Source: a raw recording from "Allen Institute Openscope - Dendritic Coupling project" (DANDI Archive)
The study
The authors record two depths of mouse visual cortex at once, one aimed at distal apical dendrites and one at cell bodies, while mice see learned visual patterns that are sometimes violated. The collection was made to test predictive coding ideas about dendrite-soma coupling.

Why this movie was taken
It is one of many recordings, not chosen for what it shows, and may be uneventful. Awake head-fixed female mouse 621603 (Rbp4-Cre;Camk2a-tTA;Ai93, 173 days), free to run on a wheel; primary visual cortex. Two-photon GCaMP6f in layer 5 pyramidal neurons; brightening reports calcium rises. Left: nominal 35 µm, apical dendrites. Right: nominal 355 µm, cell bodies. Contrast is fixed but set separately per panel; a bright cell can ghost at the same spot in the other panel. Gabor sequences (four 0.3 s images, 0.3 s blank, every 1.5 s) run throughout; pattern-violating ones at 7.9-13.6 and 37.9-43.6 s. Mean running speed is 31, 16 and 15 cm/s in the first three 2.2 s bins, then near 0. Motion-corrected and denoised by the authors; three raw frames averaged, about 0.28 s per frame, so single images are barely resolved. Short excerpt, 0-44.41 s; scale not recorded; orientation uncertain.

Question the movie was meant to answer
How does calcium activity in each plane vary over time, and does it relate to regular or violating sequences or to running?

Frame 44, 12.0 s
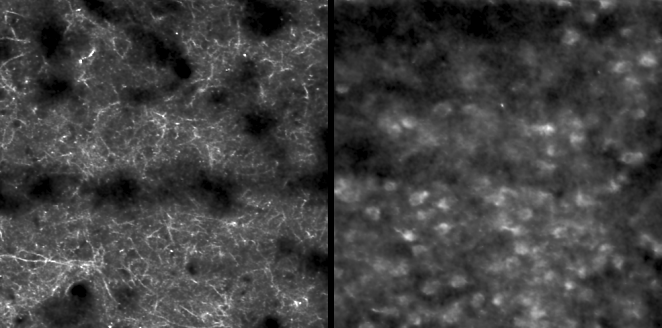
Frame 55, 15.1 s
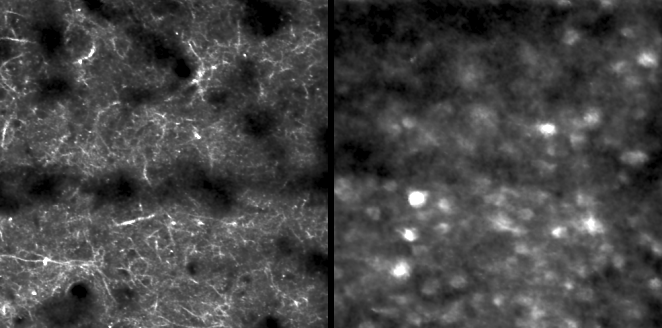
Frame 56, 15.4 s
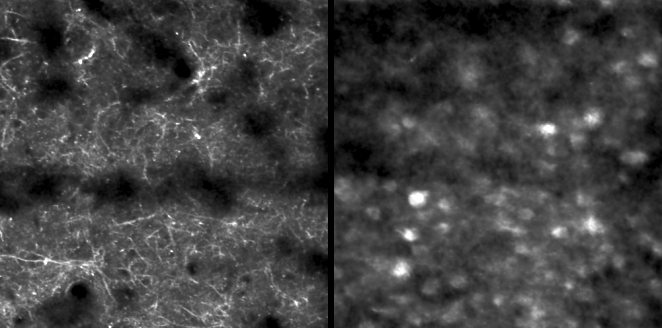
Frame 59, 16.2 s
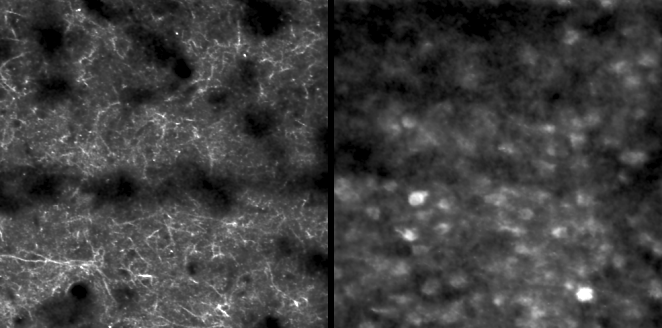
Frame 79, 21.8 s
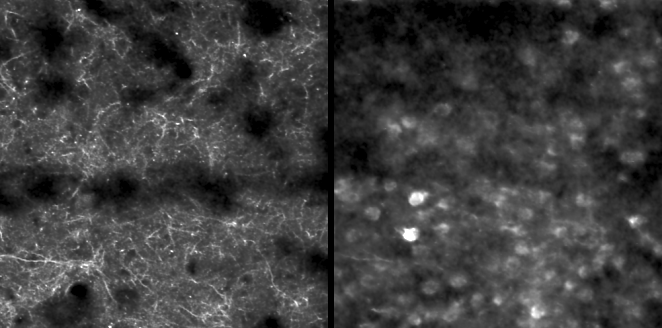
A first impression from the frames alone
Brief joint tuft and soma surge in the first regular sequence after violations. Both planes light many separate structures at 14.5-15.1 s, without running, and most fade within about a second. It is the strongest shared event in the excerpt. Its peak falls late in the sequence, where other clusters occur, so sequence drive may set the timing. Its size is unexplained: return of the expected pattern, an internal state or arousal change, and chance all remain possible. The second block ends too close to the end to test repetition.

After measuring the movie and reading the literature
Dendrite-soma surge is real, not tied to violations
For about half a second, many dendrite pieces and about a dozen cell-body-like spots in two depths of mouse visual cortex lit up together, but joint bursts occur at other times in all five other recordings opened, so nothing here ties this one to the return of the expected pattern.

What could not be tested comes first: without pupil, orientation or whole-session data, the cause of this burst is inferred, not seen.

The first reader saw a real event. At about 15.1 s, with the mouse nearly still, many apical tuft fragments and about a dozen cell-body-plane spots brightened together and mostly faded within a second. In that 0.28 s frame 41 of 221 dendritic regions and 13 of 111 deeper regions were active, with a median duration of 0.56 s. It is the largest event in both planes after running stopped, at every threshold tried; the deeper plane was more active during running.

It is not an obvious artefact. Residual motion is small, and only 3 of 54 active regions had strong same-place signal in the other panel. Two versions of a focus test flagged the deeper plane around the event, but pixels quiet throughout it matched as well as usual. Coincidence of independent regions cannot explain the dendritic burst (25 onsets together, 99.9th percentile 11); the deeper plane is weaker, and borderline on a stricter test. Averaging to 0.28 s may exaggerate simultaneity. Different groups succeed one another rather than flashing once.

The link to violations is not supported. Joint bursts appear in 5 of 5 other movies, two of them natural-movie recordings. In the same mouse next day the two largest preceded violation blocks, and the first regular sequences after violations ranked 25th and 6th of 29. Across the three other Gabor movies, 1 of 6 transitions had a clear large response and 1 more began early. The excess reaches p = 0.015 only if the movie that suggested the idea is counted; otherwise p is 0.09-0.16. All three high ranks follow the longest blocks, a pattern noticed afterwards that full sessions could test.

The reader's idea that sequence drive sets the timing fares better. Joint activity is modulated at the 1.5 s sequence rate in 4 of 4 Gabor movies (96-99% rank) and less in 2 of 2 natural-movie controls (70-83%), and in this movie with the event removed. Against it, that rate is the strongest frequency in only one movie, and the preferred phase differs between animals. It also leaves the burst's size unexplained; an effective image set or an arousal change are both open. A related study reports responses outlasting the fourth image and redraws orientation every sequence (PMC10860604).

Coupled tuft and soma events within single layer 5 neurons are known (PMC6974354). The most economical account is a large example of ordinary, sequence-timed population activity that happened to follow the violations.

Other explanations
1. Response to the return of the expected pattern, about 7%. For: 1st of 25 here; 2nd and 3rd in two other movies; all 3 transitions after 5.7 s blocks rank 1st-3rd, 0 of 4 after shorter blocks do; shift test p = 0.015 with this movie. Against: this movie chose the hypothesis, and without it p = 0.09, 0.16 and 0.11; ranks 25 and 6 of 29 in the same mouse next day; the block-length split is post hoc and one surge began before its block ended. The second block here ends 0.8 s before the clip does, so it is untestable.
2. Arousal or internal-state change without running, about 15%. For: surges without running in several movies, one a natural-movie clip at 0 cm/s; both planes' mean brightness covaries (r = 0.87), although shared bleed or focus could add to that; activity was high during running. Needed test: pupil trace, not supplied.
3. An unusually effective image set, contained within the leading explanation. The sister study redraws orientation for every sequence (PMC10860604). Needed test: orientation per sequence, not supplied.
4. Artefact (motion, focus, crosstalk), about 4%. For: low right-plane match at frames 55-58 in two of three versions of the test. Against: fixed quiet-pixel match is ordinary, shifts are small, and few regions have a matching signal in the other panel.
The remainder, about 9%, is unknown causes.

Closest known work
Nearest opened: PMC6974354 (passages): layer 5 V1 tuft, trunk and soma; widespread tuft events, almost all also seen at the soma, in darkness and with gratings, still and running. Same: brief tuft and soma calcium events in awake V1 layer 5. Differs: within single sparsely labelled neurons. What is left as new is only one example of many unmatched tufts and somata rising together across two planes.
PMC10860604 (opened in passages): earlier OpenScope study, same stimulus family, Rbp4 layer 5, dendrites and somata. Same: it states that responses to D or U persist into the blank, which fits late-sequence timing. Differs: planes imaged separately; the passages read compare pooled matching and violating sequences. I saw no analysis of the first sequence after a block or of single population surges. Captions say Figure 2A shows sequence-averaged responses.
PMC12803279 (opened in passages): V1 global deviance; no post-deviant recovery result found in them.
Not opened, abstracts only: PMC10192216 (dataset paper of the earlier study); PMC8376248 (coactive ensembles, spontaneous and evoked, V1 layer 2/3); PMC10849505 (sequence timing and omission, V1 layer 2/3).

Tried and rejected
Motion and focus and crosstalk: not the main source. Independent-region coincidence: rejected in the left plane, borderline in the right. Post-violation effect: p = 0.015 with the selecting movie; 0.09, 0.16 and 0.11 without. Processing: averaging three raw frames blurs timing to 0.28 s and can make onsets within that window look simultaneous; the authors' denoiser may spread signal over neighbouring raw frames; neither would create spatially separate structures in both planes. Fixed contrast clips the brightest pixels, so amplitudes are lower bounds and I used areas and counts. rec_15984302 has a 3-frame running mean, which blurs onsets. Excerpting matters most: these clips contain only 7 testable transitions, and the event was picked by eye as the largest. Percentages depend on thresholds set per movie. Not run, data absent: pupil, orientation, all session transitions.

